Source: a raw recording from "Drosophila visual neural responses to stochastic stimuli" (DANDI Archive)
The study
The authors alter ion channel expression in single cell types of the fly motion-detection circuit and image neurons in the optic lobe of living flies viewing visual stimuli, to ask how input timing relates to the speed tuning of direction-selective T4 (light edges) and T5 (dark edges) cells. Mi1 is an excitatory input to T4.

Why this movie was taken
It is one of many recordings across genotypes, including controls and slowpoke RNAi, made to compare T4/T5 responses; it was not picked for what it shows. This female fly overexpresses the potassium channel slowpoke in Mi1; the imaged cells are T4 and T5, carrying GCaMP6f (brighter as calcium rises). Two-photon, 930 nm. Left: fluorescence, fixed contrast. Right: dF/F against each pixel's 25th percentile in the clip, -79% (black) to +244% (white). The clip covers the first 59.69 s, raw frames 1-780 of 12762, four averaged per frame (about 0.31 s, assuming 13 Hz; the series header says 3 Hz), smoothed by 1 px. What was shown to the fly during the clip is not stored. Scale unknown; the view may be rotated or mirrored. Black margins and jumps can come from motion correction; stripes or uniform flicker are probably stray stimulus light.

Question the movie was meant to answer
Does T4/T5 calcium fluorescence change during this part of the session, and if so where, when and by how much?

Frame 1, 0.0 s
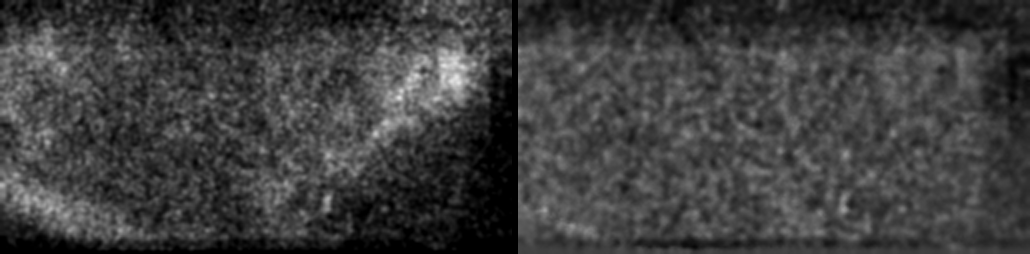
T4 and T5 neurons are the fly's first strongly direction-selective motion cells. From other work, T4 dendrites in the medulla compare inputs from neighbouring points in the visual field to detect moving light edges, T5 dendrites do the same in the lobula for dark edges, and both send axons to four lobula plate layers, one per preferred direction (PMC7069908). Mi1 excites T4, and the timing of its signal relative to other inputs should help set the speed T4 prefers. Slowpoke is a calcium- and voltage-gated potassium channel, so extra copies in Mi1 could speed repolarisation and reshape that signal. T5 does not depend on Mi1 in the same way, making it a useful comparison.

GCaMP6f shows resting T4/T5 calcium and indicator density as a dim, diffuse neuropil, with denser signal in an oblique band that contains a bright patch, and in a curved band along the opposite border. These are probably packed T4/T5 processes, but I cannot assign them to the lobula plate or to a layer. The cells appear near rest: dF/F is a fine, even mottle, probably photon noise, and even the bright patch barely stands out. Its resting brightness therefore need not mean activity.

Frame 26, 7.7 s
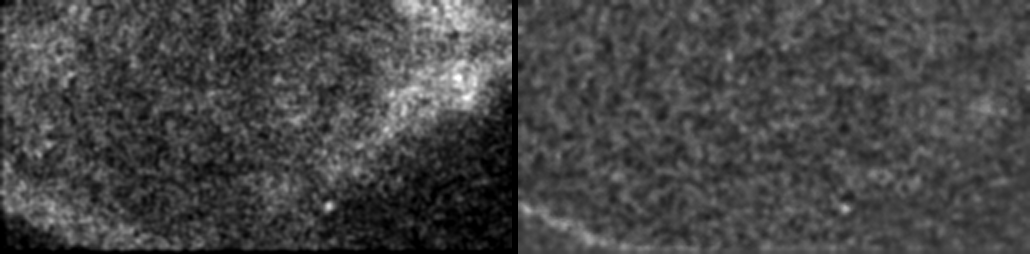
The T4 and T5 cells stay near rest, with no calcium rise that spreads through the neuropil or lasts in one band. The bright patch flickers by small amounts, and its faint dF/F lift at 7.7 s is no larger than its earlier fluctuations. In other recordings, T4/T5 fire little until an edge moves in their preferred direction, so this quiet suggests that no strongly effective motion stimulus was present. Weak or sparse responses could still be hidden in the noise. It says nothing yet about whether slowpoke in Mi1 changes T4 timing.

The thin dF/F rim along the curved band is probably a slight tissue offset, since it follows the edge and leaves the band's interior flat. The compact spot beside the oblique band, possibly a neurite or bouton, has a dark neighbour in dF/F at 7.7 s, which also favours displacement over calcium. A second dense region lies beyond the oblique band, across a dimmer gap.

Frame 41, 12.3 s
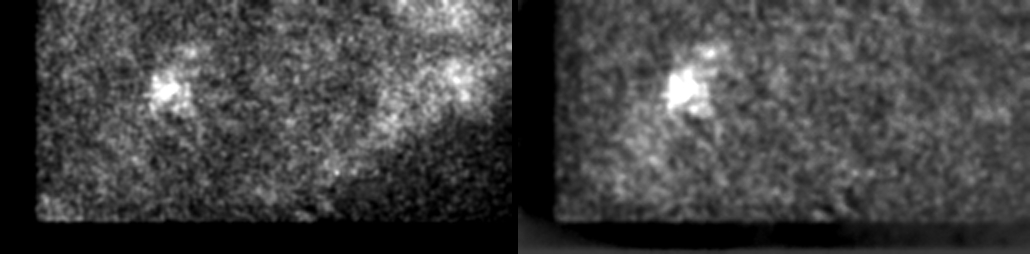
T4/T5 processes have left rest, and a compact patch of raised calcium is travelling across the neuropil. They are flat at 10.8 s. At 11.1 s a cluster lights up at the lower end of the oblique band, close to the compact spot, and at 11.4 s it already reaches the top of the dF/F range (about +244% or more) beside a thin, neurite-like line. It then moves steadily away from the band through 11.7 and 12.0 s, and at 12.3 s lies well into the neuropil. A smaller focus keeps pace with it on the inner side of the oblique band.

T4/T5 cells map visual space, so a moving edge should recruit neighbouring columns in turn, as this orderly travel shows. The stimulus is not stored, but most other flies of the same study that I compared brighten at this same point of their sessions, so it is probably a shared visual stimulus. The oblique band and compact spot keep their places, and the signal starts before the wide blank margin opens at 12.0 s. That margin therefore did not cause it, although small movements may add to details. Which of the cells are T4 cannot yet be told.

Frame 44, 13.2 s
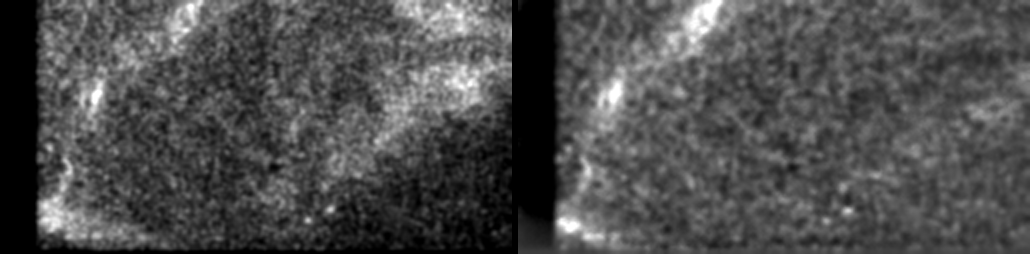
The calcium signal has crossed the neuropil and now fills a broken arc along its far border. The cluster becomes a narrow bar at 12.6 s, farther from the oblique band, then a patchy strip at 12.9 s, when a separate streak and a patch at the field corner also light up. By 13.2 s the T4/T5 processes it passed are near baseline, while a thin, curved, neurite-like strand has appeared between streak and patch.

This continues the path begun at 11.1 s: the main cluster covers about a third of the field's width in 1.5 s, each group bright for only a few tenths of a second. Neighbouring cells recruited in turn by a moving edge explain the order, and a second fly of this genotype, without such frame jumps, shows a similar travelling patch at the same time. An imaging plane sweeping through labelled tissue would have had to leave the oblique band unchanged, which it did not: the band keeps its resting shape. Its brief, edge-like dF/F rise at 12.9 s comes from a small sideways offset. The bright corner patch is probably part of the curved band, where displacement and calcium are harder to separate.

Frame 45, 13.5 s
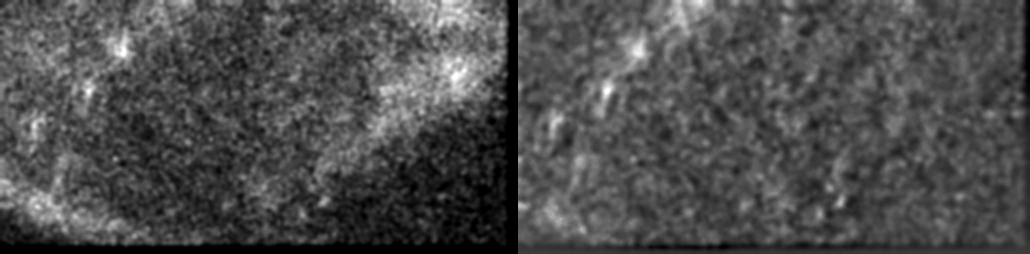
The calcium signal is dying away at the end of its path. The arc along the neuropil's far border has dimmed and split into separate foci and short, neurite-like pieces, and the T4/T5 processes behind it are at baseline. The curved strand is no longer where it was at 13.2 s; a hooked strand lies farther along the arc, though I cannot say it is the same neurite.

An edge that has passed these cells' receptive fields would leave them in this way, each group dropping back as its drive ends, and GCaMP6f could fade this far within a frame or two. The broad blank margin beside the arc has closed in the same frame, and small shifts may change which neurites are cut. The oblique band stays near baseline in dF/F, with only small paired bright and dark spots at its edge, as a displacement of a few tenths of the band's width would give. With the corner uncovered, the curved band runs through it with only a weak dF/F rise, so much of the corner's earlier brightness was probably resting label.

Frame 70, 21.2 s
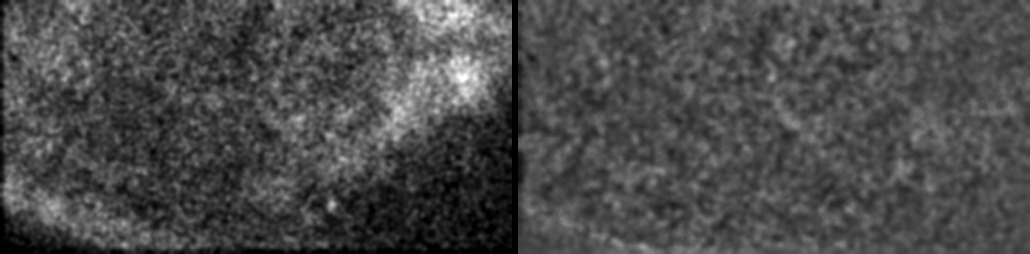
The T4 and T5 processes are back near resting calcium and stay there. Only traces of the arc remain at 13.8 s, it has gone by 14.8 s, and no focus brightens again through 21.2 s. The oblique and curved bands look as they did before, so the travelling response left no lasting calcium change.

The dark area outside the labelled tissue is now about 17% brighter than it was before the response, and stays so. Other flies show the same step at the same time, in one of them several-fold, so it is probably stray light from a brighter screen and not fluorescence. A bright edge that swept the screen and left it lit would explain both the step and the travelling signal. From other work T4 answers bright edges and T5 dark ones (PMC7069908), so the cells active at 11-13 s were probably mostly T4. Their silence now fits that view: steady light contains no motion.

At 21.2 s a faint, thin dF/F line crosses the middle of the neuropil. It barely exceeds the mottle, so I do not count it as a response. The rim along the curved band still looks like slight displacement.

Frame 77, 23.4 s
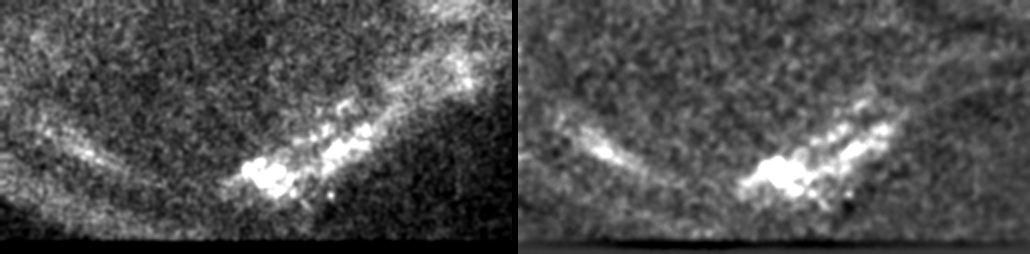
Some T4/T5 processes have raised their calcium again, over a wider front than at 11 s. They stay near rest through 22.8 s. At 23.1 s a strip along the lower part of the oblique band and a separate streak inside the curved band brighten together. By 23.4 s both are stronger, and the lower oblique band holds two roughly parallel beaded rows and a cluster at the top of the dF/F range (about +244% or more). The beads could be boutons, and the rows could be terminals in neighbouring layers, though I cannot assign either. The bright patch farther along stays near baseline, so this is not uniform stray light.

The tissue is offset slightly, by no more than a small part of the band's width, and the compact spot gains a dark neighbour. That is far too little to light up both sites, which build largely in place while the bands and spot remain recognisable. Other flies of the study also brighten at this time. A second moving stimulus is therefore the likely cause, entering at the same end of the neuropil as the one at 11.1 s.

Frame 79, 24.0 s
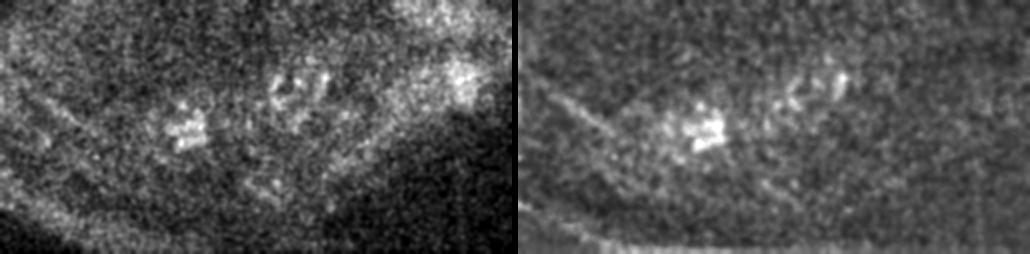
The T4/T5 calcium signal is moving off the oblique band and into the neuropil, column group by column group. At 23.7 s only a few beads of the saturated cluster remain near their earlier place, and the outer row has nearly gone, while another focus shines on the band's inner side. By 24.0 s the first site holds only weak fragments. A compact cluster, faintly visible at 23.7 s, now stands out farther in, with dimmer hooked pieces beside it, and the streak inside the curved band thins to a fine line.

This is the same heading as the sweep at 11-13 s, through much the same sites, so an edge moving the same way across the map of visual space would explain it. The drop within 0.6 s is possible for GCaMP6f. The compact spot fades and the small offset of 23.4 s reverses, so minor movement is present, but the resting pattern of the bands matches quiet frames and does not suggest that the plane left this tissue. I read the inward shift mainly as a wave of activity, without being able to name the layer.

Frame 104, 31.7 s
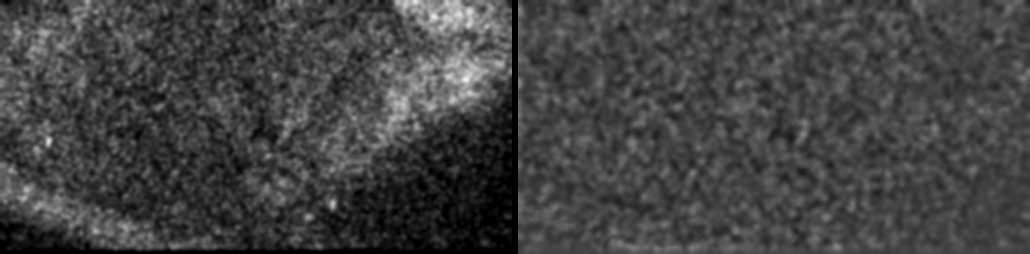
The T4 and T5 processes finish a second sweep and then return to near-resting calcium, staying there through 31.7 s. The inner cluster does not simply vanish: it moves on across the neuropil at 24.3 and 24.6 s, is a soft patch near the far border at 24.9 s, a faint haze there at 25.2 s, and a short, sharp neurite-like piece at the field's edge at 25.5 s. By 26.2 s nothing remains. This is a progressive recruitment and release of neighbouring processes, over about 2.5 s, as a moving edge would give.

The dark area outside the tissue is now about a fifth dimmer than before this sweep, below its starting level, and other flies show the same fall. The screen has probably gone dark again. A dark edge that crossed it would chiefly drive T5 (PMC7069908), so this sweep was probably mainly T5 where the first was mainly T4. That is an inference from stray light, since the label itself does not separate them.

The resting pattern of both bands is unchanged, so neither sweep left a lasting calcium change.

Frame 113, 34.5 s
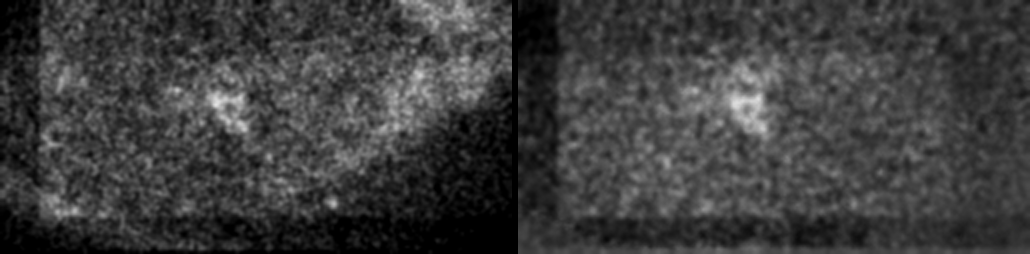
A third calcium response runs through the T4/T5 processes, and this one enters from the opposite side. The cells stay near rest through 32.6 s. Weak patches appear near the far border at 32.9 s and join into a faint arc at 33.2 s. By 33.5 s the arc contains a short neurite-like streak, and a patch of the curved band brightens. By 33.8 s a diffuse haze replaces the streak; a small cluster near the far border at 34.2 s then gives way at 34.5 s to one nearer the middle of the neuropil, inside a wider dF/F rise.

The arc at 33.5 s closely matches the one that ended the first sweep at 13.2 s, so the cells are being recruited in reverse order, as an edge moving the other way would do. Other flies brighten at the same time, and one of this genotype also reverses its direction. A plane crossing curved tissue could reverse too, but not in step across animals.

The compact spot and lower oblique band stay registered. The bright patch farther along has dimmed because blank margins are partly averaged in, not because its calcium fell.

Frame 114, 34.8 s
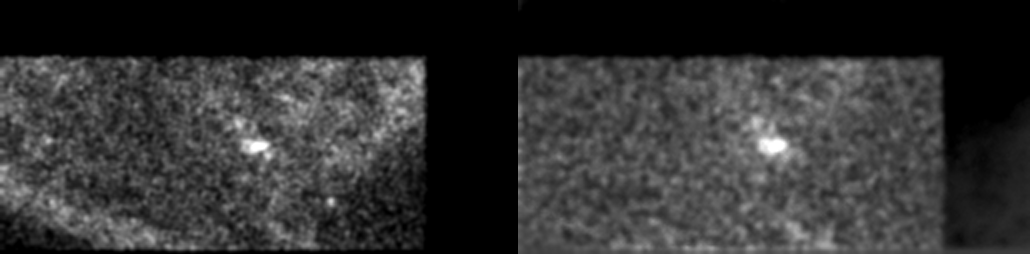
The T4/T5 response advances toward the oblique band. The broad cluster of 34.5 s has given way to one small focus, near or above the top of the dF/F range (about +244%), closer to the compact spot and the oblique band, with a dimmer tail. The step continues the line of travel since 34.2 s, so neighbouring terminals are probably being driven in turn.

The blank margins have switched to the opposite sides within 0.3 s, yet the compact spot holds position, and the resting pattern away from the bright processes fits as well as in quiet frames. That argues against a new depth. So large an alternating jump is hard to credit to the brain and may come from the alignment itself, though I cannot show this.

The wider dF/F rise has largely gone, as GCaMP6f could allow once the drive moves on. The curved band is back in clear view with little dF/F change. The bright patch is hidden by the margin, so it gives no evidence here.

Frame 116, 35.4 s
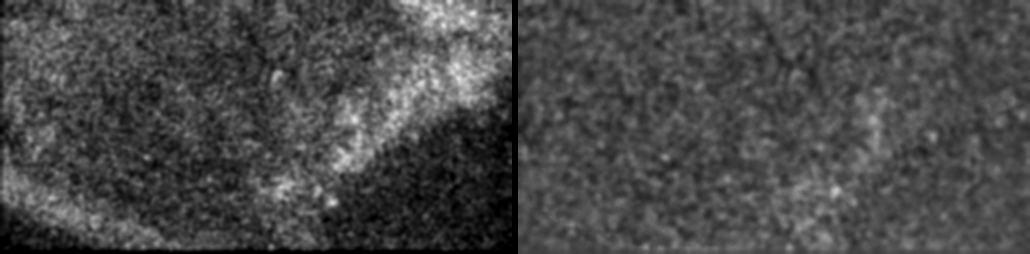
The T4/T5 response reaches the oblique band and fades there, completing the reverse sweep. At 35.1 s the focus beside the compact spot has faded to a weak trace and a new one, near the top of the dF/F range (about +244%), stands on the band's inner side, with a faint line at the band's lower end. By 35.4 s only a faint streak and a weak haze around the lower band remain.

This pattern resembles the opening of the first sweep at 11.1-11.4 s, so the route is now retraced from its end to its beginning. Each focus leaves a weak trace where it stood while the compact spot holds position, so they are probably separate processes, excited briefly and in turn as an edge passes their receptive fields. The 35.1 s frame seems to average scans before and after an alignment jump, which dims its margins without moving the tissue.

By 35.4 s the margins have closed and the bright patch is back at near-baseline dF/F. Its earlier dimming was lost coverage, not a fall in calcium.

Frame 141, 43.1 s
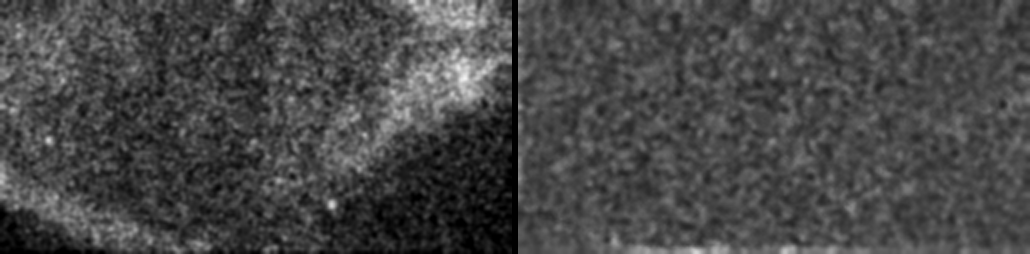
The T4 and T5 processes return to near-resting calcium after the third response, with no new response seen through 43.1 s. The weak haze around the lower oblique band and the streak on its inner side fade after 35.7 s and have cleared by 36.6 s, leaving only fine dF/F mottle in the neuropil. The margins had closed and the compact spot was in place while the haze lingered, which suits a decaying calcium signal in the last cells to be driven.

The dark area outside the tissue has brightened again by about a fifth, as it did after the first sweep and as it does in other flies. The screen was therefore probably lit by a bright edge once more, which makes the third response mainly T4, driven in the direction opposite to the first. Steady light then leaves these motion cells quiet. The thin dF/F strip along the lower border is probably an edge effect of motion correction, not active terminals.

Light has now gone up, down and up, so a darkening would be the natural next change.

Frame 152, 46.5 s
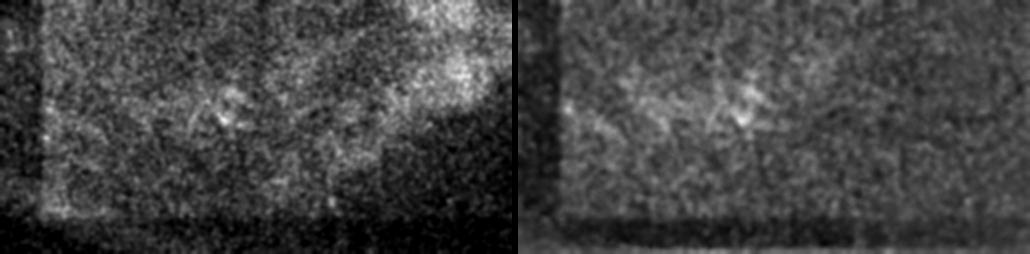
A fourth calcium response has begun in the T4/T5 processes, starting well before any large alignment jump. The cells stay near rest through 44.9 s. At 45.2 s a faint dF/F lift appears near the neuropil's far border, and by 45.8 s it has become a short, beaded streak while the oblique and curved bands keep their places. At 46.2 s a thin streak lies inside the curved band. By 46.5 s the beaded streak has gone and a compact cluster, with neurite-like strands and a wider haze, lies nearer the middle of the neuropil.

The signal again enters from the far side and heads for the oblique band, as the third did and opposite to the first two. It lights a soft patch where the second sweep ended at 24.6-25.2 s. Successive terminals driven by an edge moving in this direction would give this order, and most other flies of the study brighten at the same time.

Broad, partly filled margins at 46.5 s suggest this average spans an alignment jump. They hide the end of the curved band but do not create the signal, since its onset came a second earlier.

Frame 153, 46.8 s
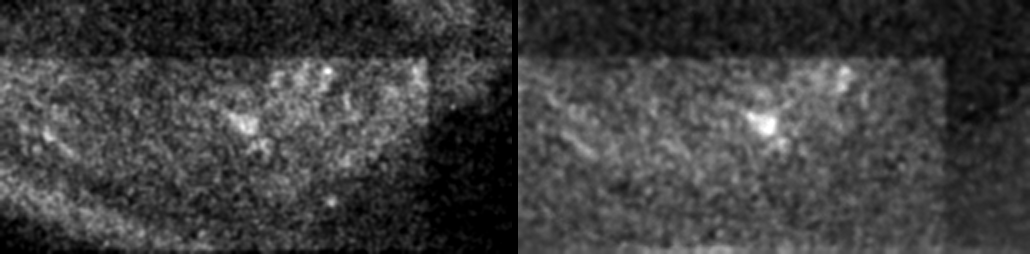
The raised T4/T5 calcium continues toward the oblique band. At 46.8 s the cluster is more compact and brighter, near the top of the dF/F range (about +244%), and lies slightly closer to the oblique band than at 46.5 s. Smaller bead-like foci, possibly boutons, have appeared along that band's inner side, and a thin streak persists inside the curved band. The next columns along the route are being recruited while the earlier ones are still active, as expected when an edge crosses overlapping receptive fields.

The blank margins have switched to the opposite sides while the compact spot holds position, so sideways alignment is good. The offset is almost the same one that recurred at 34.8 s, and repeating one large offset suits an alignment error better than a moving brain, though I cannot prove it. The cluster lies very near the 34.8 s focus, so the two sweeps probably share part of the map of visual space.

The curved band is back in view with little dF/F change. The bright patch lies in a partly filled margin, so its dimming is not evidence of falling calcium.

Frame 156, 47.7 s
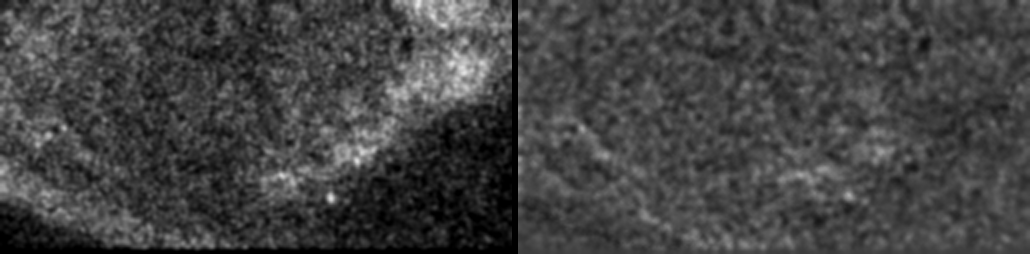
The calcium signal reaches the lower oblique band, spreads along it and then collapses. At 47.1 s the 46.8 s cluster is down to a weak strand. Two groups are bright instead, both reaching the top of the dF/F range (about +244%): one in the lower band and one on its inner side. By 47.4 s they form a nearly continuous beaded strip along the band, while a streak persists inside the curved band. By 47.7 s the margins have closed and only weak fragments remain.

This strip and streak closely resemble the 23.4 s pattern, but there they opened the response and here they close it. The fourth sweep thus retraces the second backward, as the third retraced the first. The same T4/T5 columns crossed by an edge in opposite directions would do this, with different direction-tuned subtypes in neighbouring layers carrying each sweep. I cannot separate those layers here.

Loss of most signal within about 0.3 s is fast, though possible, for GCaMP6f. The tissue is offset slightly and the compact spot fades and returns, so small movement may sharpen the drop. Weak band signal at 47.7 s is probably residual calcium.

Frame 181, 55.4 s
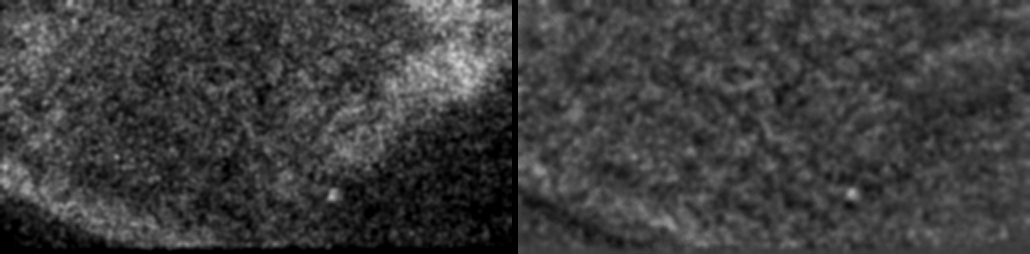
The T4 and T5 processes return to near-resting calcium after the fourth response and show no clear response through 55.4 s. The fragments in the lower oblique band and the streak inside the curved band are essentially gone by 48.0 s, so the calcium behind them was short-lived.

The dark area outside the tissue has fallen by about a fifth, as it did after the second sweep, and other flies show the same fall. The screen was therefore probably darkened again, which makes this fourth sweep mainly T5, driven in the direction opposite to the second. The sequence so far reads as bright edge, dark edge, then both again the other way.

By 55.4 s the brain has shifted slightly. Both dense bands gain a dF/F lift on their inner side and darken on their outer side, and the compact spot moves slightly the same way, as displacement would give. Thin, wavy, neurite-like lines appear in the middle of the neuropil, but they barely exceed the mottle. No bright focus accompanies this shift, which supports reading the earlier foci as calcium.

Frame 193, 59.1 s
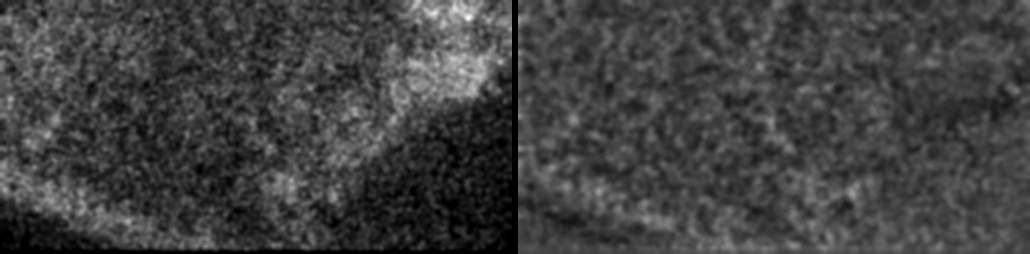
The T4 and T5 processes stay close to resting calcium through 59.1 s, about 14 s after the fourth response began. Unequal gaps do not argue against a repeated stimulus: the same processes meet an edge early or late in its crossing depending on which way it travels. The second pair of responses entered from the far side of the neuropil, and if the next enters from the oblique band again, a longer wait is expected. Stray light in some other flies is already climbing again by 57 s.

The brain makes small, reversible shifts through this interval, and the curved band's paired bright and dark rim comes and goes with them. No process brightens strongly alongside, so displacement of this size is not enough to produce the earlier bright foci.

At 59.1 s the lower oblique band shows a weak, patchy dF/F lift, and faint wavy lines reappear in the middle of the neuropil. The compact spot has faded and has a dark neighbour, so displacement contributes. The lift lies where the first two sweeps began, so early calcium is also possible, and I cannot separate the two in this frame.

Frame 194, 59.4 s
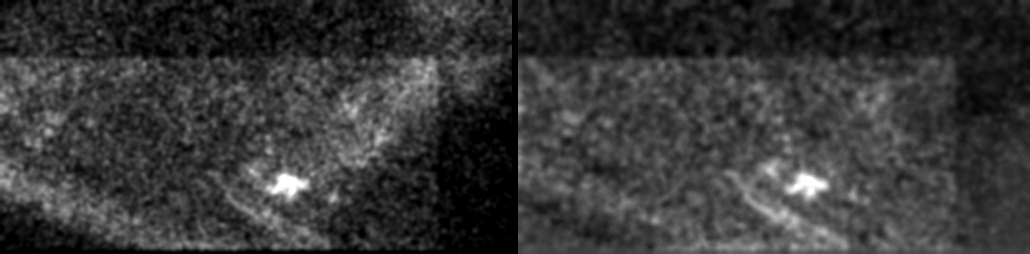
A fifth calcium response has begun in the T4/T5 processes, at the site where the first one began. At 59.4 s a compact cluster reaches the top of the dF/F range (about +244% or more) at the lower oblique band, with a weaker patch on its inner side. A thin, curved neurite with a few bead-like swellings, possibly boutons, appears beside it. The pattern closely matches 11.4 s, about 48 s earlier, down to the thin line beside the cluster, so the stimulus has probably returned to its first direction.

If the order holds, this is another bright edge and mainly T4, but I cannot read the stray light here because wide, partly filled margins open in the same frame. GCaMP6f could rise this fast, and the 59.1 s lift may have been its start. Other flies brighten at this time too.

The tissue sits slightly off its usual place and its resting pattern fits a little less well than before, so a small depth change may add to this frame. The curved band barely changes, and the bright patch lies in a margin.

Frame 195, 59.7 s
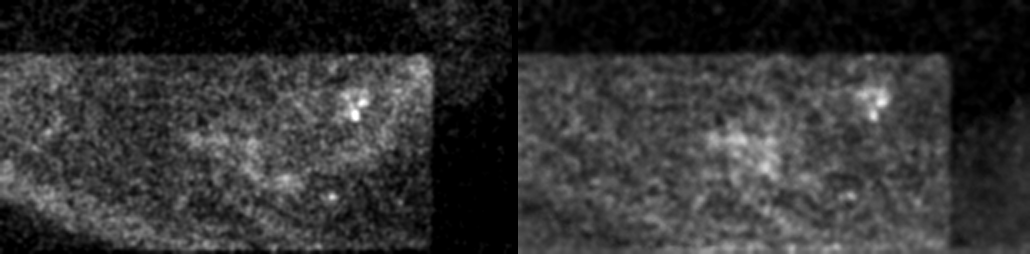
The T4/T5 calcium signal moves off the oblique band into the neuropil, as it did in the first sweep. The saturated cluster in the lower band is down to a weak remnant by 59.7 s, and the curved neurite has gone. A patchy haze now lies deeper in the neuropil, and a compact focus has appeared on the inner side of the oblique band, at a place close to the foci seen at 11.7, 23.7, 35.1 and 47.1 s. The same processes have thus answered in all five responses, in both directions of travel.

The margins are now fully dark, so this average probably no longer spans a jump, and the compact spot holds position. The oblique band looks thinner and slightly displaced, so a small change of depth is possible, but a recurring site in a recurring order favours active terminals.

The clip ends mid-response. Calcium rose locally and briefly five times, reaching about +244% or more, most likely as edges swept the visual field in alternating directions. Without the stored stimulus the edges remain inferred, and one fly cannot show what slowpoke in Mi1 changes.

